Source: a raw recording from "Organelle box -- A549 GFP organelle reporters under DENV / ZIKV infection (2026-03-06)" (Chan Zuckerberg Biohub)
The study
Live A549 human lung adenocarcinoma cells, each well carrying one GFP-tagged organelle marker, were imaged in 3D every 6 h on a spinning-disk confocal, either uninfected or in wells given dengue or Zika virus. With this marker there are 9 dengue fields (well C4), 8 Zika fields (D4) and 17 uninfected fields (A4, B4).

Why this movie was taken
It is one of many fields in a survey of organelle reporters under infection, not chosen for what it shows. This field is from dengue well C4. Left: GFP-ATG101, a marker for autophagosome formation sites, as a maximum projection that may not span the cells' whole depth (gamma 0.7, fixed contrast; brightest parts can saturate). Right: label-free phase, one plane. No channel reports which cells are infected. There are 4 frames, at 0, 6, 12 and 18 h after the first; filming began a few hours after virus was added, dose not given. 0.353 µm per pixel. Cells can move, divide or detach unseen between frames; bleaching, drift and focus are uncorrected. Fields of one well may overlap and are not independent replicates.

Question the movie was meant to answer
Do the distribution and brightness of GFP-ATG101, and the cells' shape and number, change over 18 h in a dengue-exposed well, and how does this compare with uninfected and Zika wells?

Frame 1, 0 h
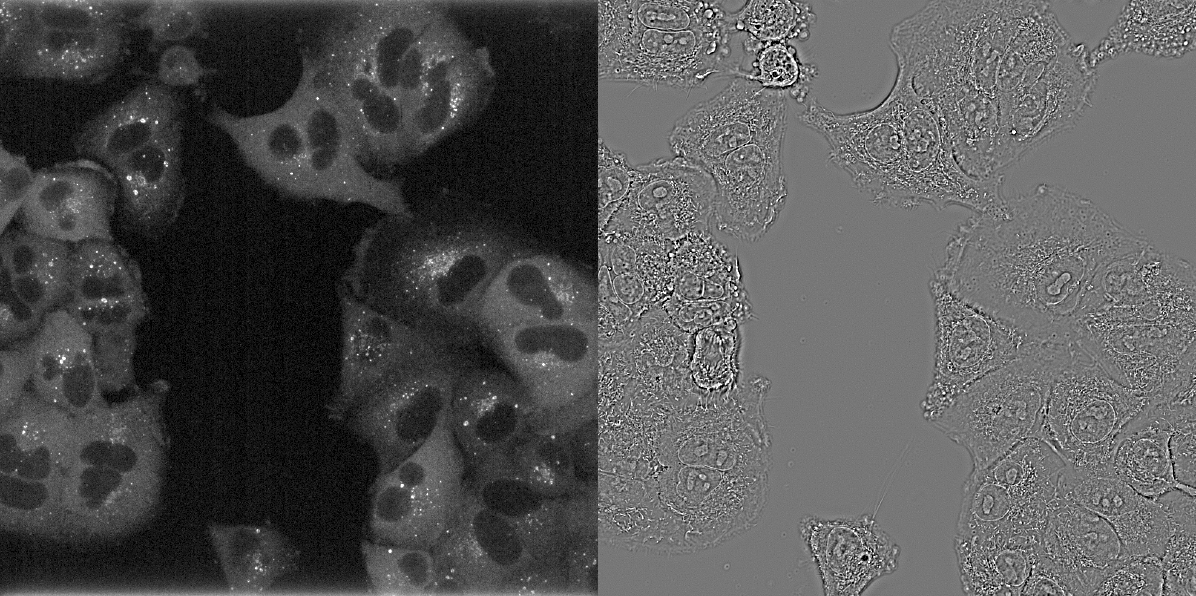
These A549 cells hold most of their GFP-ATG101 in a soluble cytosolic pool, with a smaller share gathered in puncta. From other work, ATG101 pairs with ATG13 in the ULK1-FIP200 kinase complex (PMC7337493). When nutrient signalling through mTORC1 falls, or other stress acts, the complex gathers at ER-associated sites and starts phagophore formation. Dengue replicates in invaginations of the ER and has been reported to induce and use autophagy (PMC3185800), so the experiment asks whether this initiation machinery shifts over 18 h.

The cells are mostly spread in epithelial islands around bare substrate, with ruffled free edges. GFP-ATG101 fills the cytoplasm but is largely excluded from the nuclei, several of which look lobed or paired. Puncta vary from cell to cell: one large, dim cell bordering the gap has a dense juxtanuclear cluster, while brighter neighbours have smaller, less striking ones. The puncta are compatible with basal autophagy initiation, but a single time point cannot show flux, and some may be reporter aggregates or autofluorescent lysosomes.

On the left island's free edge, a rounded-up, barrel-shaped cell is probably dividing: it is held by short retraction fibres, and GFP-ATG101 fills it with no dark nucleus, as expected once the nuclear envelope has broken down. Two other rounded cells, between the upper-left and upper islands, are coarse-textured with dark inclusions and beaded edges; they could be loosely attached, stressed or dying. Virus was added hours earlier, so this is not a pre-infection baseline, and no cell can be called infected.

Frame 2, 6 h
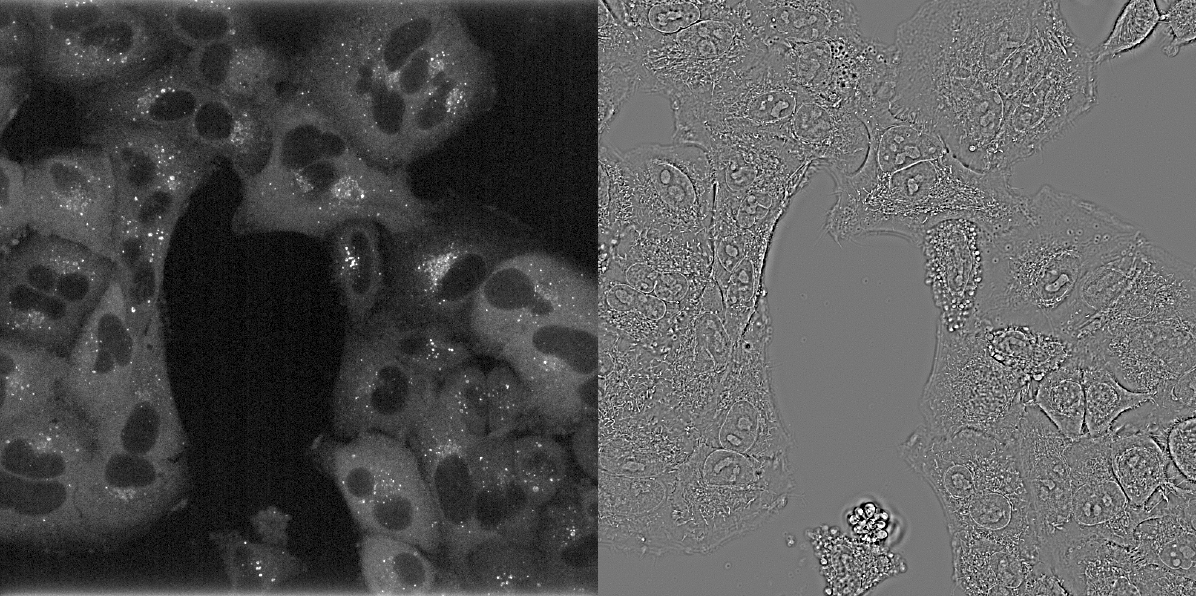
The cells have been closing bare substrate by spreading and moving collectively, so at least some migration and adhesion machinery still works. The left and upper islands now meet across the top of the gap. At mid-gap, the left margin has advanced by roughly 10 µm while the right has hardly moved. Elongated cells line the left margin, whose smooth, concave edge suggests tension along it, perhaps from an actin cable, though actin is not labelled. Spread cells now occupy the places of the rounded cells. One near the upper left carries dark inclusions like those of the coarse-textured pair, so at least one of that pair may have respread rather than died.

Division appears to continue on the right: two compact cells share a straight, fresh-looking border, probably as recent daughters, and a large, smooth, rounded cell at the field's edge, nearly free of puncta, may be in mitosis.

GFP-ATG101 remains largely cytosolic, with no obvious field-wide shift into puncta. The large, dim cell keeps its juxtanuclear cluster. A cell in the upper island now has a similar cluster, and a narrow, granular cell at the gap's right edge carries bright puncta beside its nucleus. These could reflect local autophagy initiation, aggregates or lysosomal material, and need not mean infection.

Beside the isolated lower cell, a rounded, heavily blebbed body is probably a dying cell, cause unknown.

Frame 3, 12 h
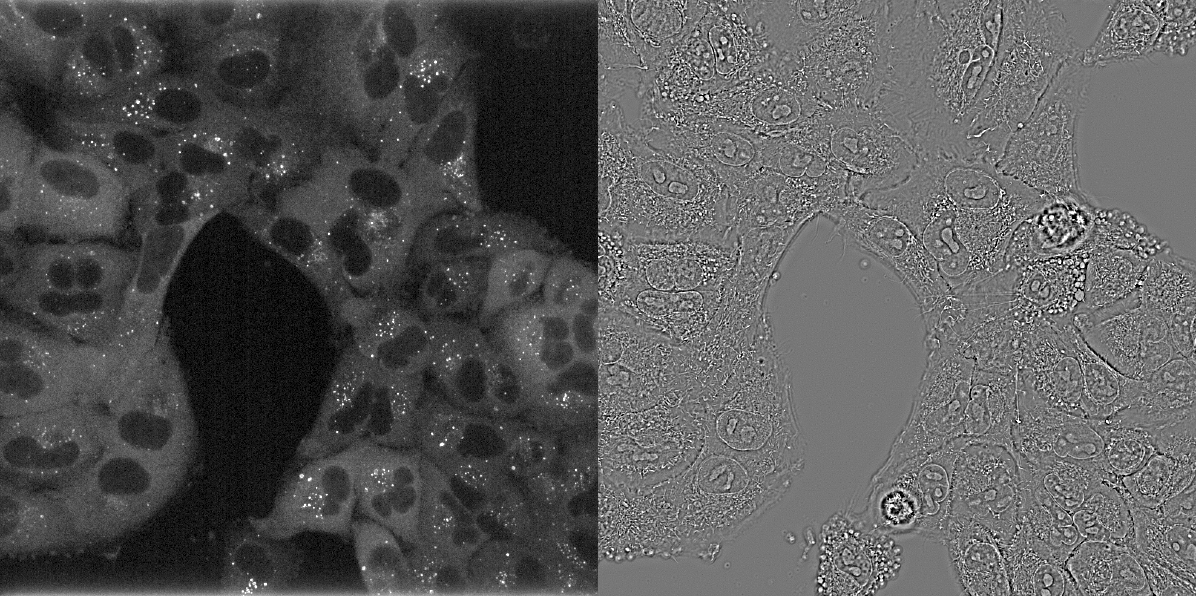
The epithelial sheet is still advancing into bare substrate, probably through continued spreading and cell rearrangement. The central gap has narrowed, mainly from above and from the right, where an elongated cell now lines the smooth arc that the narrow granular cell occupied. The right margin has advanced by about 9 µm on average and the left by only about 4 µm. The left margin is no longer evenly concave: its lower part bulges outward where a broad, spread cell pushes into the gap, which fits protrusion there better than a tightening cable.

GFP-ATG101 keeps its large cytosolic pool, but discrete perinuclear puncta are now more frequent, mostly in right-hand cells and also in the newly joined upper sheet. The density of bright puncta across the field has risen by about a tenth since 6 h. The large, dim cell with the dense cluster can no longer be identified; it may have moved, changed shape or dispersed its cluster. The puncta may reflect more initiation sites or slower turnover, but neighbour exchange, focus and aggregates could also explain the difference.

Two compact, coarse-textured bodies, one at the gap's lower right edge and one in the upper-right sheet, are probably dying cells or corpses lying on or engulfed by neighbours. The lower one is close enough to the earlier blebbed body to be the same corpse. Death remains sparse and cannot be assigned to dengue.

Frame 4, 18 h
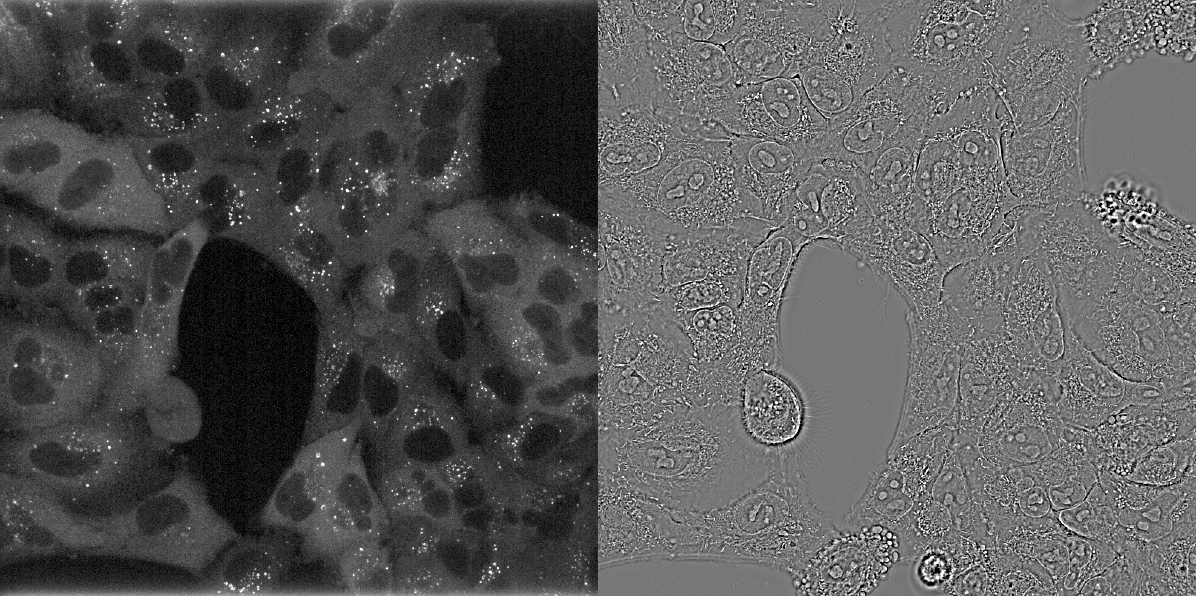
The sheet has pinched off the gap's lower end: a left-hand cell has spread across the lower opening and now meets, or nearly meets, cells on the opposite side. The middle of the gap has also narrowed, from about 51 to 43 µm, so adhesion and protrusion still work late in the series.

On the left margin, a cell has rounded up and bulges into the gap. Two similarly bright, spread neighbours stood here at 12 h; probably one rounded up while the other spread across the opening. The rounded cell is probably in mitosis: its outline is smooth rather than blebbed, fine retraction fibres radiate from it, and GFP-ATG101 fills it without the usual dark nucleus, as expected once the nuclear envelope breaks down. A faint dark central streak could be condensed chromosomes, though early death or detachment remains possible. It shows almost no puncta; in other cells, ATG13 puncta formation is repressed during mitosis (PMC7138195), but rounding or focus could also hide them.

Elsewhere, perinuclear puncta have become more frequent again on both sides of the field, with no loss of the cytosolic pool. Bright puncta are now about a third denser than at 0 h, while faint ones are not. More recruitment per site or slower turnover could do this, although slightly sharper focus may contribute. Coarse or compact, probably dying bodies remain few. Nothing within this field alone can be attributed to dengue.

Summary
A549 cells keep most GFP-ATG101 in a cytosolic pool, largely excluded from nuclei, and a smaller share in puncta. From other work, ATG101 pairs with ATG13 within the ULK1-FIP200 complex (PMC7337493), which gathers at ER-associated sites to start autophagosomes. Puncta therefore suggest initiation but cannot show flux.

At 0 h the cells formed separate epithelial islands, some with juxtanuclear puncta, and a rounded cell on the left edge was probably dividing. By 6 h the islands had joined above the central gap, along a smooth, concave left margin, and a probable daughter pair lay on the right. By 12 h the sheet had narrowed the gap from above and the right, and discrete perinuclear puncta were widespread in right-hand and upper cells. By 18 h the lower opening had closed or nearly closed, puncta were more frequent on both sides, and a rounded, probably mitotic cell bulged from the left margin. The middle of the gap narrowed steadily, from about 66 to 43 µm.

The cytosolic pool persisted throughout. The few coarse or blebbed, probably dying bodies never became general cell loss. Spreading, adhesion and probably division thus continued in this dengue-exposed field.

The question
GFP-ATG101 distribution changes modestly. Bright puncta rise from 12.4 to 16.6 per 1000 µm² of cell area over 18 h (+34%), while faint puncta stay level. Median cytosolic brightness is flat, although it differs between cells.

Cells go from covering about 62% of the field to 84%. More nuclei appear to occupy it, but division and immigration cannot be separated without tracking. Death stays sparse.

The same measure was applied to a few other fields. A second dengue field rose 48% (11.5 to 17.0), and two Zika fields rose 61% and 39%. Two uninfected fields, one per control well, changed by +7% and −9%, although one gained cell cover as strongly as this field. Rising bright puncta therefore went with virus exposure in this small sample, but did not separate dengue from Zika. Cytosolic brightness was steady in all of them, and coarse, bead-edged cells also occurred without virus. This is suggestive only: two of 17 uninfected fields, two of nine dengue (one well) and two of eight Zika (one well) were compared. Focus is uncorrected, spots became slightly sharper in this field, one uninfected field started with more puncta, and no cell is known to be infected.

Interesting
1. Many cells contain paired, clustered or deeply lobed nuclei from 0 h onward. The uninfected fields contain them too, so infection is not needed; they may be polyploid cells from failed cytokinesis, or a feature of this reporter line. The nuclear shapes are clear, but the cause is unknown, and projection can overlap neighbouring cells. A DNA and membrane stain in parental and reporter cells would test this.

2. A dense, sometimes star-like juxtanuclear GFP-ATG101 cluster appears in an upper-island cell at 6 h, with similar ones nearby at 12 and 18 h. Compact juxtanuclear clusters also occur in uninfected cells, so they need not be viral. They could mark initiation machinery or late vesicles gathered near the centrosome, or an aggregate. I have low confidence in the identity and in it being one cell. Co-staining FIP200, LC3, LAMP1, pericentrin and dengue NS3, with nocodazole treatment, would separate these.

3. Puncta do not simply follow reporter abundance. Some dim cells have many and some bright ones few, but across small patches of this field brightness and puncta are only weakly and positively related, with no inverse trend. Recruitment may vary independently of abundance, although bright cytosol can mask puncta. Confidence is low. Single-cell segmentation, plus ULK1 inhibition and endogenous ATG13 staining, would test it.

